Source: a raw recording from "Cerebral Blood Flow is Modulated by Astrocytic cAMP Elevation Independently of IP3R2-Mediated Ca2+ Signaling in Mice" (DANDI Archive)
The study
Astrocytes wrap the brain's blood vessels. The authors ask whether raising astrocytic cAMP changes vessel diameter, and whether this needs calcium release through IP3R2. bPAC, a bacterial adenylyl cyclase that makes cAMP under blue light, is expressed in mouse cortical astrocytes by AAV. Comparisons include control mice and IP3R2 knockouts.

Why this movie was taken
It is one of a set of bPAC recordings in IP3R2 wild-type and knockout mice; this one is an awake wild-type male, about 15 weeks old. Somatosensory cortex is seen from above with a one-photon macroscope. Albumin-mScarlet labels plasma, so surface vessels are bright; astrocytes, cAMP and calcium are not shown. Left: fluorescence. Right: smoothed change from the first 14 s (grey none, white +5%, black -5%). Bright lines along both walls mean widening, dark lines narrowing; one of each means movement. Blue light: 14.2-15.2 s; its leak into the camera can dim all vessels. The 89.4 s excerpt has 150 frames, 0.6 s apart, each averaging three raw frames. Sideways shifts and broad brightness changes were corrected, but slow, even vessel brightening can reflect background bleaching. Scale not recorded; view may be rotated or mirrored. Not selected for its content, so it may be uneventful.

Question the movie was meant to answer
Does the diameter of surface vessels change after the blue-light pulse and, if so, in which vessels, in which direction and when?

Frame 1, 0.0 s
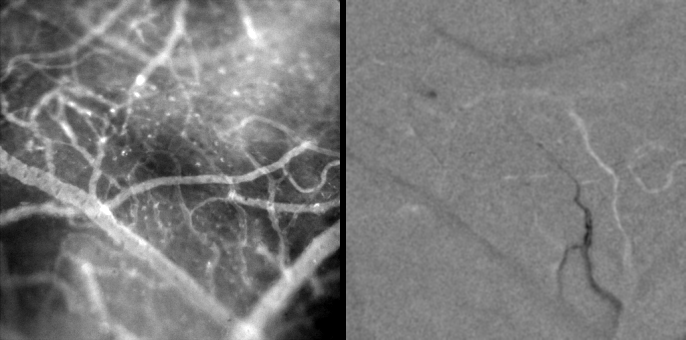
The surface vessels of this awake mouse's cortex carry mScarlet-labelled plasma. Two wide trunks converging toward one edge are probably veins collecting from finer tributaries. Arteries cannot be identified securely from shape alone. In arteries, contractile smooth muscle sets diameter, while venules have sparser mural cells and change calibre more slowly and passively. Astrocyte endfeet wrap vessels within the cortex, and their counterpart at the brain surface is the glia limitans. The light pulse at 14.2 s should make bPAC raise astrocytic cAMP. The test is whether vessels then dilate or constrict, with IP3R2 available in this wild-type animal.

The network is now unstimulated, but it is not static. A thin branching vessel reaching one trunk is darker than its own baseline average, while a neighbouring tributary of that trunk is brighter. Opposite signs in neighbours argue against bleaching or a shared brightness change. Both signals mostly fill the vessel instead of tracing paired walls, so they probably reflect plasma and red cells mixing in different proportions, since red cells exclude the dye. A small calibre difference is possible in vessels this thin. The wide trunks show no paired wall lines, only faint shading along one, so their diameters sit near baseline. Any later response must stand out from this spontaneous variation.

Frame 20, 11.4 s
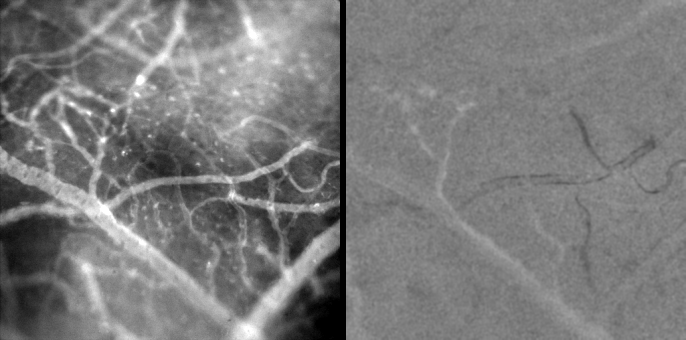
The cortex is still before its light pulse, and its vessels keep fluctuating on their own. The thin tributaries reverse sign within about two seconds. At 7.8 s one is dark above a branch point but bright below it; by 9.6 s its upper stretch is bright while its neighbour is strongly dark, and both have mostly faded by 11.4 s. That patchiness supports changing red-cell and plasma content, probably from uneven capillary flow, better than wall movement, though small calibre changes remain possible.

The long curved vessel crossing between the trunks behaves differently. It narrows slightly at 3.6 s, widens by about 4% at 4.8 to 5.4 s with both walls bright, and then narrows by about 4% by 10.8 s, with both walls dark from 9.6 to 11.4 s. It therefore swings to either side of its resting calibre. This suggests spontaneous vasomotion driven by smooth muscle, making it the best candidate artery so far. One large trunk and its side branch are now faintly brighter throughout, without paired wall lines, so widening is not shown. A bPAC response must exceed or outlast these swings.

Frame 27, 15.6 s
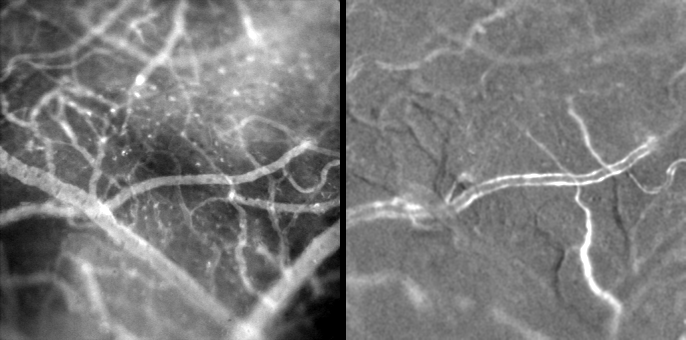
The long curved vessel has begun to dilate. Paired bright lines trace its walls at 15.0 s, within about a second of light onset, when it is about 6% wider. By 15.6 s the widening reaches about 16%, roughly four times its swings before the pulse, and extends to its continuation beyond the venous trunk. Its curled side branch widens too, and a separate winding vessel on the far side of the field gains paired bright lines, so smooth muscle is probably relaxing across several arterioles. Astrocytic cAMP could start this, but so could light acting directly on the vessels or arousal. The tissue shifts slightly at 15.0 s; that alone would not brighten both walls, but it suggests the mouse may have moved.

The thin vessels mostly carry flow changes: before the pulse, dark and then bright segments pass along one, under or over the artery, toward the other trunk, supporting venous drainage. A neighbouring tributary, dark at 13.2 s, then fills strongly, its bright front reaching that trunk by 15.6 s, probably plasma-rich blood. Neither trunk clearly widens; their dimming at 14.4 s fits light leak.

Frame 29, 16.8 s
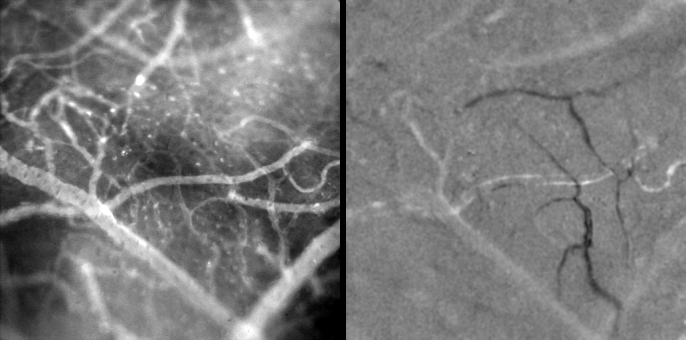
The artery loses its dilation almost as quickly as it gained it. It is still about 11% wide at 16.2 s with both walls bright, but only about 3% wide at 16.8 s, when one wall at a time stays bright. Its continuation beyond the venous trunk and the far-side winding vessel return as well. A rise and fall within about two seconds fits poorly with a lasting cAMP signal: in neurons, a cAMP-gated current peaked 1.2 s after a brief bPAC pulse and took 10 s to decay by half (PMC8522238). With the tissue movement at 15.0 s, brief arousal or a startle to the light is more likely. Other recordings of this set agree: an IP3R2 knockout dilated with tissue movement at its pulse, while another recording of this mouse showed nothing beyond its usual swings. A later, sustained phase remains possible.

The tributaries clear the plasma-rich blood. Dark fronts follow the bright segments past the artery toward the trunk, and by 16.8 s the central tributary and its side branches are dark and nearly vanish in the fluorescence, probably filled with red-cell-rich blood. The trunk that receives them shows faint paired edges at 16.2 s, a widening of at most 1 to 2%; plasma along its walls or slight defocus could mimic this.

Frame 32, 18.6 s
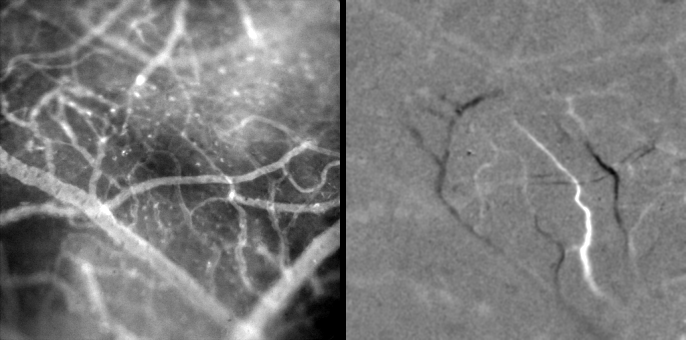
The artery has swung from dilation to a slight constriction. Paired dark lines trace its walls at 17.4 s, about three seconds after light onset. They strengthen at 18.0 s and shorten and fade by 18.6 s, so the narrowing is brief. Coming straight after the dilation and resembling the narrowings before the pulse, it fits vasomotion: smooth muscle probably contracted again after relaxing. A cAMP-triggered constriction is possible, but nothing yet lasts long enough to separate it from spontaneous rhythm.

Plasma-rich blood refills the central tributary. Its dark column washes out by 18.0 s, then almost its whole length turns strongly bright within a single frame, while its side branch stays dark. That difference points to separate feeding streams, not shared dilation, though some widening may contribute. A dark, probably red-cell-rich stream also enters the other venous trunk from a tributary and appears to hug the entry side, as laminar flow in veins would predict. Neither trunk shows a calibre change.

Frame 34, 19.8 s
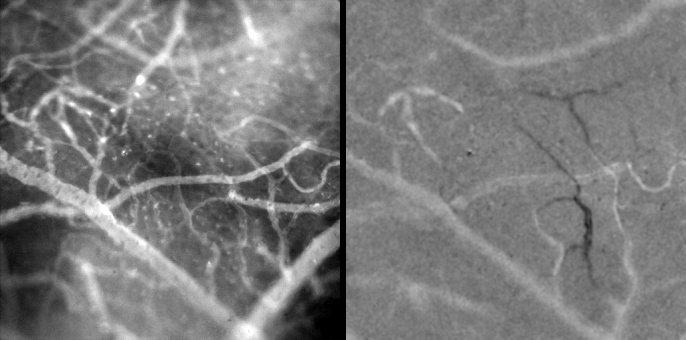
The artery's brief narrowing ends. Its paired dark wall lines break up at 19.2 s and are gone by 19.8 s, when a faint, mostly lumen-filling brightening replaces them. Faint paired edges near the central tributary's crossing allow slight redilation, but the narrowing lasted only about two seconds, which still fits vasomotion better than a sustained cAMP response. The venous trunks and a broad, blurred vessel brighten diffusely too. Such a shared rise over about a second seems too fast for bleaching and probably reflects plasma content or slight focus change, so it does not show widening.

The tributaries keep delivering alternating streams. The central one empties its plasma-rich blood into the trunk at 19.2 s, where the trunk itself shows a bright patch, confirming venous drainage; by 19.8 s red-cell-rich blood has probably replaced it, though dark edges in its lower stretch allow some narrowing. In its neighbour, a bright segment follows a dark one toward the same trunk. The dark stream along the other trunk has washed out.

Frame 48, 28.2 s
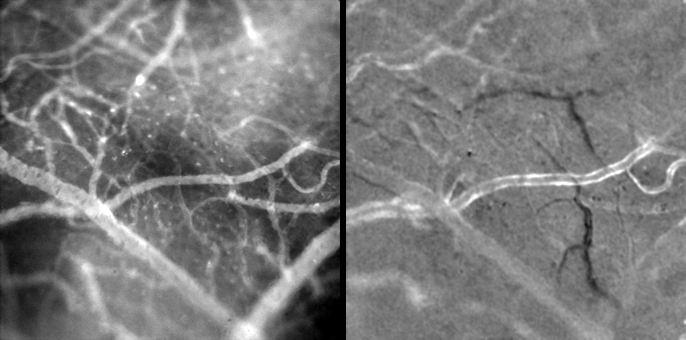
The artery enters repeated dilation, reaching about 15% by 28.2 s, about 14 s after light onset, nearly matching its widening just after the pulse. Smaller dilations come first, about 5% at 21.0 s and 8% at 25.8 s, with near-baseline calibre from 22.2 to 24.0 s. By 28.2 s both walls are bright along its whole length and its continuation beyond the venous trunk, and the winding far-side arteriole again shows paired lines. The curled side branch stays bright throughout, but its width rises and falls with the artery, so the lasting brightness is probably plasma content, not sustained widening.

Smooth muscle is probably relaxing across several arterioles. This fits a delayed cAMP effect, but the tissue moves clearly at 27.6 to 28.2 s, just as the large rise begins. Small body movements are prime drivers of spontaneous blood-flow fluctuations in awake animals (PMC8802326), so arousal or movement is at least as likely; persistence will help judge.

The central tributary still alternates plasma-rich and red-cell-rich blood, and is dark again at 28.2 s. The trunks show no clear widening.

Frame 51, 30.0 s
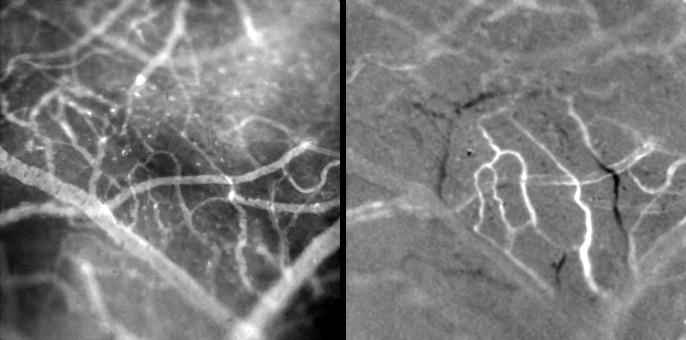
The artery peaks at 28.8 s, about 17% wider than at rest, then gives up most of this dilation. It is still about 14% wide at 29.4 s with paired bright walls, but only about 6% wide at 30.0 s, and the far-side arteriole fades with it. Smooth muscle has probably regained tone, so this again looks like one swing, not yet a sustained cAMP response. The curled side branch stays bright but narrows in step, while the artery's continuation beyond the trunk keeps some widening.

Plasma-rich blood meanwhile floods the small veins. In the central tributary, a bright front replaces the dark column from upstream and nearly reaches the trunk by 30.0 s. A looping network of fine vessels, faint at 29.4 s, fills almost at once. A bright stream then hugs the adjoining edge of the other trunk, which supports venous drainage with laminar flow. The preceding arterial dilation may have helped push this blood through. The trunk receiving the central tributary shows faint paired edges at 29.4 to 30.0 s, about 2% widening. Slight passive filling after the artery's peak could explain it, but plasma along the walls or focus could contribute.

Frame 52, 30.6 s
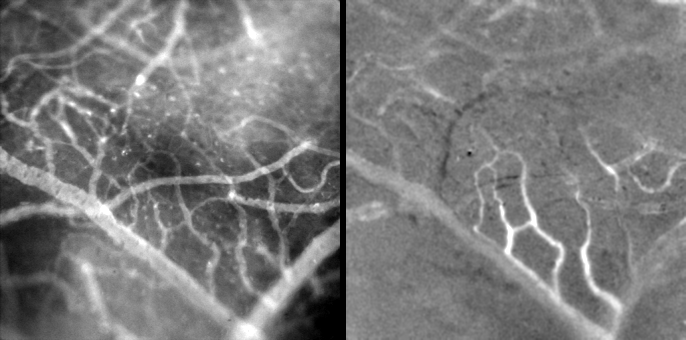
The artery finishes its return from the strong dilation, about 16.5 s after light onset, and starts to overshoot. Its paired bright wall lines are gone along most of its length and its average width is at baseline, while short dark lines trace both walls where the looping network crosses it, so smooth muscle there has probably contracted slightly past baseline. The curled side branch remains bright, but its width is back at baseline, so that brightness is probably residual plasma content and the branch regains tone with its parent. This favours vasomotion or a passing arousal over a sustained cAMP effect.

The small veins drain their plasma-rich blood. In the looping network, the bright segment leaves the upper arches and fills the lower limbs, replacing a dark stretch, then runs as a stripe along the near wall of the venous trunk. The central tributary clears from upstream while its lower end empties into the confluence. In its neighbour, the dark segment has washed out and a bright front has just passed the artery. The trunk beside the looping network brightens diffusely, without paired wall lines, so its widening is still not shown.

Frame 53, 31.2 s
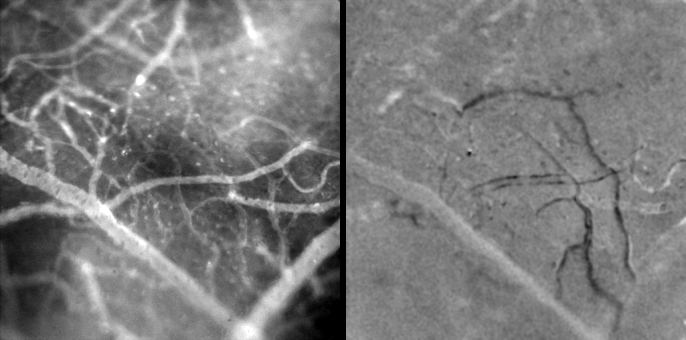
The artery's constriction deepens and lengthens, about 17 s after light onset. The short dark wall stretches of 30.6 s become paired dark lines along much of its middle course, and it is now about 5% narrower than at rest, so smooth muscle has probably contracted past baseline, as it did at 17.4 to 18.0 s. The curled side branch has also narrowed slightly, although plasma keeps it brighter than baseline, so parent and branch gain tone together. This alternation still favours vasomotion or recovery from a passing arousal; a late cAMP-driven constriction would need to last.

The looping network loses its plasma-rich blood within one frame, and the stripe along the trunk's near wall disappears with it, as expected if that network fed the stripe. The central tributary, its side branches and its neighbour turn dark together, continuous with a dark vessel farther upstream. Red-cell-rich blood probably fills them: the central tributary dims strongly without becoming measurably narrower. The trunk beside the looping network remains diffusely brighter, without evidence of widening.

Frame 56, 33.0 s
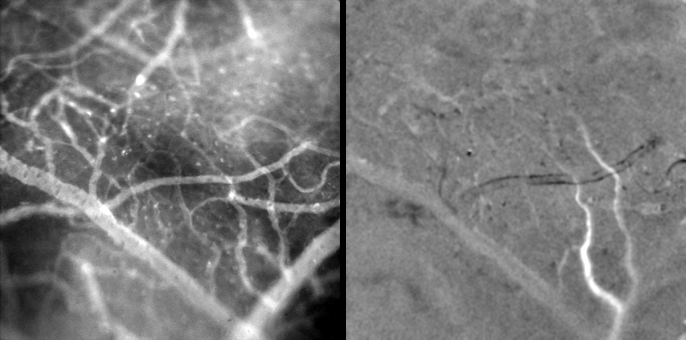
The artery's constriction holds and spreads, about 17 to 19 s after light onset. Paired dark wall lines persist along its middle course through all three steps and extend toward its far end, with the vessel 5 to 6% narrower than at rest. The curled side branch, already slightly narrowed, now loses its brightness and turns dark at its outer end, so contraction and plasma dilution probably combine there. The constriction has held for roughly 2 s, about as long as the milder narrowing seen before the pulse, so its duration does not favour cAMP. Rebound from the strong dilation is the simpler reading.

The red-cell-rich blood clears from the tributaries. At 31.8 s part of it moves down the looping network, so the upstream vessel probably drains both ways. Plasma-rich blood then follows down the central tributary, reaching the trunk by 33.0 s. Its neighbour's one-sided bright edge was a separate stream: by 32.4 s a joining side branch visibly feeds it. The large trunk dims, then brightens diffusely, without calibre change.

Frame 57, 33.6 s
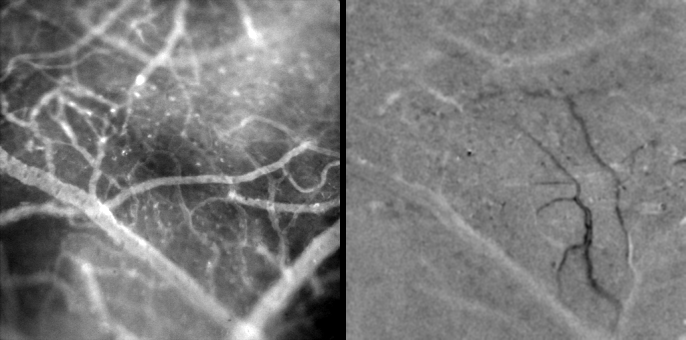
The artery's constriction largely ends about 19 s after light onset. Its paired dark wall lines disappear within one frame, leaving a dark stretch along one wall near the central tributary's crossing and faint remnants toward the far end, while the dark arc at the curled side branch's outer end shortens. Its width is back at baseline, so smooth muscle has probably relaxed. A constriction of about 3 s, following directly on a strong dilation, looks like rebound or vasomotion and gives no support for a late cAMP-driven constriction.

Red-cell-rich blood probably replaces the plasma-rich stream in the central tributary, which darkens with both side branches and nearly vanishes in fluorescence. In its neighbour, a dark front continuous with the upstream vessel has passed the artery and pushes the remaining bright segment toward the confluence, supporting venous drainage. The large trunk and a blurred vessel brighten diffusely, without clear widening.

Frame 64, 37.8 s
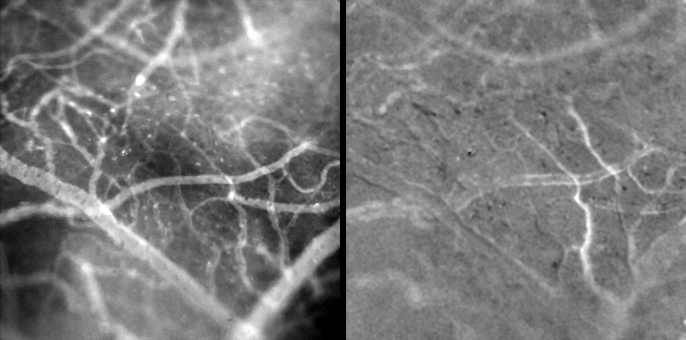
The artery makes one small swing and then starts to dilate again. It widens by about 5% at 35.4 s, with paired bright walls along it and a slight widening of the curled side branch, and its smooth muscle then regains tone, returning the vessel to baseline by 37.2 s. By 37.8 s it is about 5% wider once more. The tissue moves at 37.2 s, just before this second rise, so movement or arousal may drive the new dilation but cannot explain the first one. Vasomotion is another candidate: resting awake mouse cortex shows it in intermittent bursts at 0.05 to 0.25 Hz (PMC12361817). Since the artery has been back at baseline, nothing sustained points to a delayed cAMP effect.

The central tributary receives two separate plasma-rich streams. The first, part-way down at 34.8 s, gives way to a dark column by 36.0 s; the second enters below the artery at 37.2 s and reaches the trunk by 37.8 s. The trunks show one-sided edges or diffuse changes, without clear widening.

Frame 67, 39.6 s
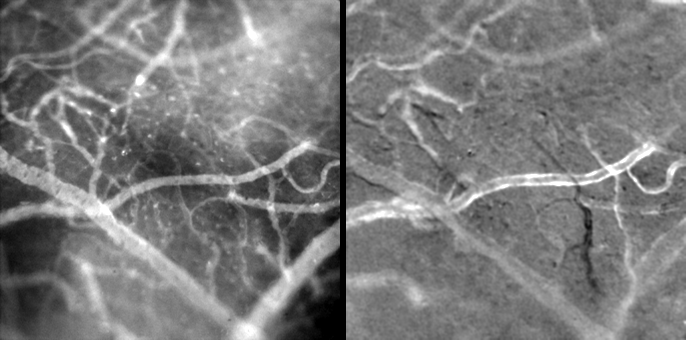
The artery's dilation builds into a broad, field-wide event about 25 s after light onset. It widens at each step, from about 5% at 37.8 s to 19% at 39.6 s, already more than either earlier peak, and both walls are bright along its whole length, its continuation beyond the venous trunk and the curled side branch. The far-side winding arteriole brightens from 38.4 s, suggesting that smooth muscle is relaxing across several arterioles. This rise started from baseline after the tissue movement at 37.2 s, so movement or arousal is its most visible companion. Displacement alone would not brighten both walls. A delayed cAMP contribution cannot be excluded, but the earlier small dilation had already ended and does not extend this one.

Plasma-rich blood peaks in the central tributary, then clears from upstream; by 39.6 s, red-cell-rich blood has probably replaced it. The looping network fills from its arches to its lower limbs, and a stripe again appears along the trunk's near wall, supporting drainage there. The trunk receiving the central tributary has begun to show slightly brighter edges, a widening of about 2% at most; otherwise the trunks brighten diffusely.

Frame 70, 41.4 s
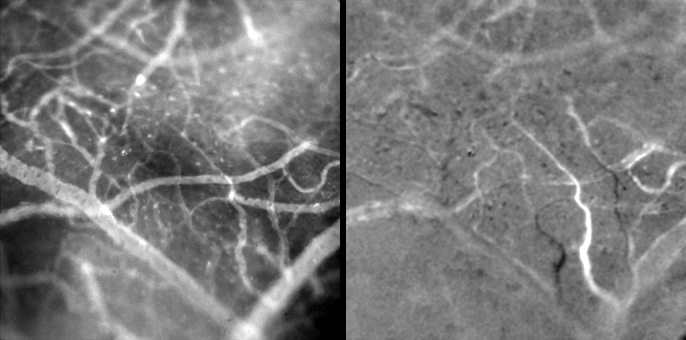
The artery reaches the widest calibre so far at 40.2 s, about 21% above rest and 26 s after light onset, then loses it within about a second. It is still about 15% wide at 40.8 s but only about 2% wide at 41.4 s, with bright walls reduced to faint traces along most of it. The far-side winding vessel falls with it, so several arterioles are probably regaining smooth-muscle tone together. The curled side branch stays bright, but its width is back near baseline, so plasma content explains most of that; the artery's far end keeps some widening. The fast decline, as after the earlier peaks, again favours vasomotion or arousal over a sustained cAMP effect.

Red-cell-rich blood reaches the confluence down the central tributary at 40.2 s. A plasma-rich front then passes the artery at 40.8 s and fills the tributary to the confluence by 41.4 s, while a side branch stays dark as a separate stream. The looping network refills and its stripe along the trunk wall returns. The trunk receiving the central tributary shows paired bright edges at 40.2 to 40.8 s, about 3% widening, just behind the arterial peak. Slight passive filling would fit, though plasma along the walls or focus could add to it.

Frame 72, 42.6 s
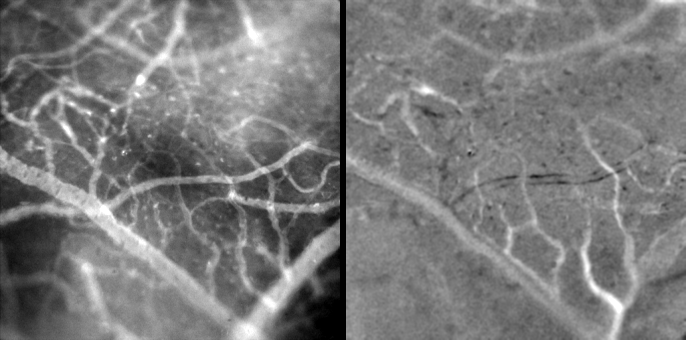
The artery overshoots into constriction about 28 s after light onset, within one frame of losing its broad dilation. Paired dark lines trace both walls along its middle course at 42.0 s and remain at 42.6 s, with the vessel about 6% narrower than at rest, so displacement is unlikely and smooth muscle has probably contracted past baseline. The curled side branch and the continuation beyond the venous trunk lose their widening too. This repeats the sequence after the 15.6 and 28.8 s peaks. A recurring dilation followed by constriction favours slow vasomotion, or repeated arousal with rebound, over a sustained cAMP effect.

The small veins pass on their plasma-rich blood. It reaches the confluence in the central tributary by 42.0 s, then clears from upstream. In its neighbour, a bright front crosses the artery and replaces the dark segment down to the confluence. The looping network's bright segment moves from its arches into its lower limbs, washing out a dark outlet beside the trunk. The large trunk brightens diffusely, without paired wall lines.

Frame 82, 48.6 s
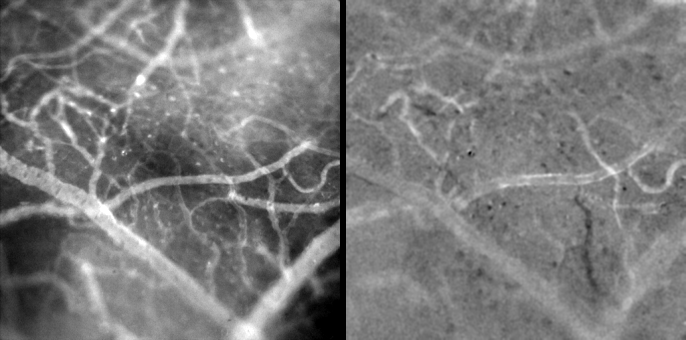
The artery leaves its constriction and makes only a small dilation, about 5% at 48.6 s, 34 s after light onset. It stays 4 to 6% narrower than at rest through 45.0 s, with paired dark walls reaching its far end, then returns to slightly above baseline by 45.6 s. Paired bright lines run along most of it at 48.6 s. The curled side branch relaxes at the same time as the artery; its lingering brightness afterwards is probably plasma. This swing is about a quarter of the 40.2 s peak and no larger than those before the pulse, so the series of large dilations has paused. It comes about 8 s after that peak, which fits ordinary vasomotion, but one small swing does not establish a regular rhythm. Whether cAMP raised the size of the earlier swings cannot be judged from the short baseline.

Separate plasma-rich streams travel down the central tributary, one reaching the confluence by 45.6 s and another by 47.4 s. Red-cell-rich blood probably fills it by 48.6 s, while its neighbour runs out of phase. The looping network's plasma signal washes out by 43.8 s. The trunks change only diffusely, without clear widening.

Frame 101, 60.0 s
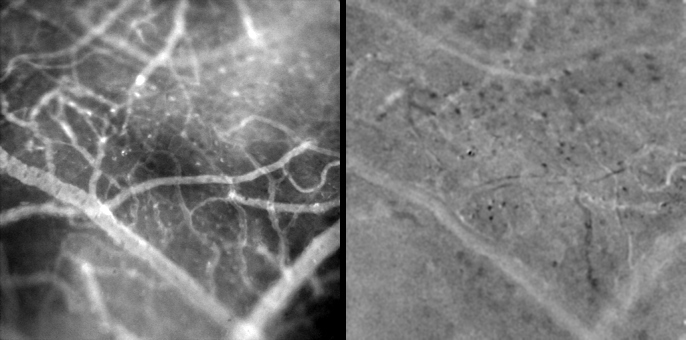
The artery keeps oscillating 34 to 46 s after light onset, in small and irregular swings. Its smooth muscle relaxes and contracts repeatedly: the bright wall pairs of 48.6 s fade to near baseline at 50.4 s, return at 52.2 s, and give way by 54.0 s to paired dark lines reaching the continuation beyond the venous trunk. Dilation is back at 56.4 to 58.2 s, then slight constriction at 60.0 s. The dilations reach only about 7%, a third of the 40.2 s peak, and come 4 to 5 s apart, so irregular vasomotion or repeated arousal fits. Slight tissue movement at 56.4 s precedes the second of them. No sustained cAMP effect is evident: the curled side branch stays bright through most swings, but its width follows the artery.

In the neighbouring tributary, plasma-rich blood passes the artery and reaches the trunk by 54.0 s, then mostly clears. The central tributary loses its dark column, fills with plasma-rich blood together with a side branch at 58.2 s, and is dark again by 60.0 s. The large trunk grows brighter from 54.0 s, mostly across its lumen; its width does not measurably change, so plasma content or background bleaching probably explains it.

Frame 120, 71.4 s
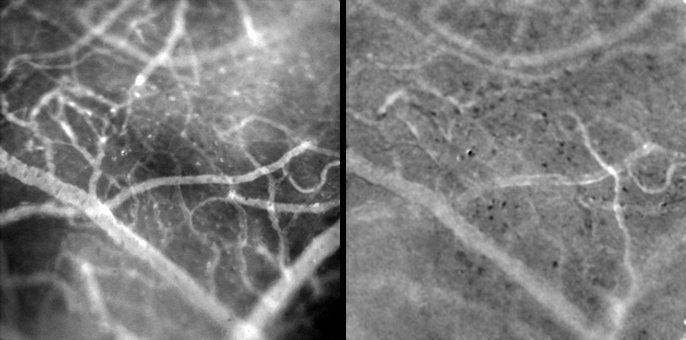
The artery keeps oscillating 46 to 57 s after light onset without settling at a new calibre. The slight constriction of 60.0 s deepens to about 5% at 61.2 s, then gives way to a gentle dilation that reaches 5 to 6% at 65.4 to 66.0 s, with paired bright wall lines along nearly its whole length. It is about 4% narrower than at rest at 68.4 s, and bright walls return at 71.4 s, as smooth muscle probably relaxes, contracts and relaxes again. These small swings, about 5 to 7 s apart, still favour irregular vasomotion or repeated arousal over a lasting cAMP effect. The curled side branch nearly returns to baseline brightness at 61.8 and 69.6 s.

Plasma-rich blood fills both the central tributary and its neighbour at 61.8 s, with the artery near baseline, so filling need not accompany arterial dilation. Both then darken. The central tributary refills at 65.4 s, and again together with its neighbour at 70.8 s; by 71.4 s it has mostly cleared while the neighbour stays bright to the trunk, as separate feeding streams predict. The large trunk stays diffusely bright, most at 66.0 and 71.4 s, without clear widening; plasma content, focus or bleaching could contribute.

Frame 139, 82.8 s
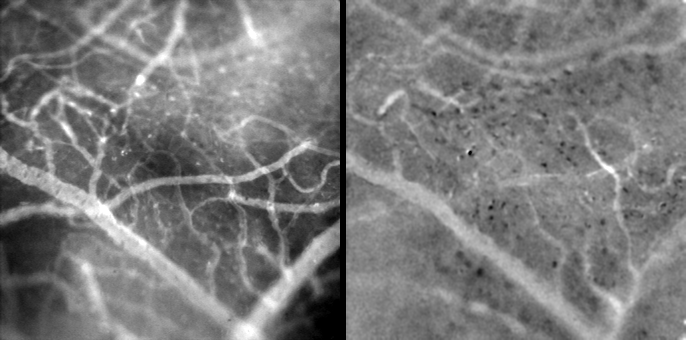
The artery keeps oscillating 57 to 69 s after light onset, with no sustained new calibre. Its paired bright wall lines last through 73.2 s, with a widening of only 4 to 5%, then paired dark lines run along its middle and far course. It stays about 5% narrower than at rest from 74.4 to 76.2 s, as smooth muscle probably contracts past baseline. A slight dilation of 2 to 3% returns at 79.2 s and gives way to faint dark lines by 81.0 s. At 82.8 s the bright edges are short and mostly one-sided, so slight displacement may contribute. These swings are about as large as those before the pulse, which favours vasomotion over a lasting cAMP effect.

In the central tributary, probably red-cell-rich blood comes twice, at 73.2 s and, with its side branch, at 76.8 s. Plasma-rich blood fills it at 82.2 s and empties into the confluence by 82.8 s. In the neighbour, a dark segment upstream of the artery at 81.0 s is replaced by a strong bright stream reaching the trunk. The large trunk stays diffusely brighter, most at 82.8 s; plasma content or bleaching is the likely cause, since its width does not clearly change.

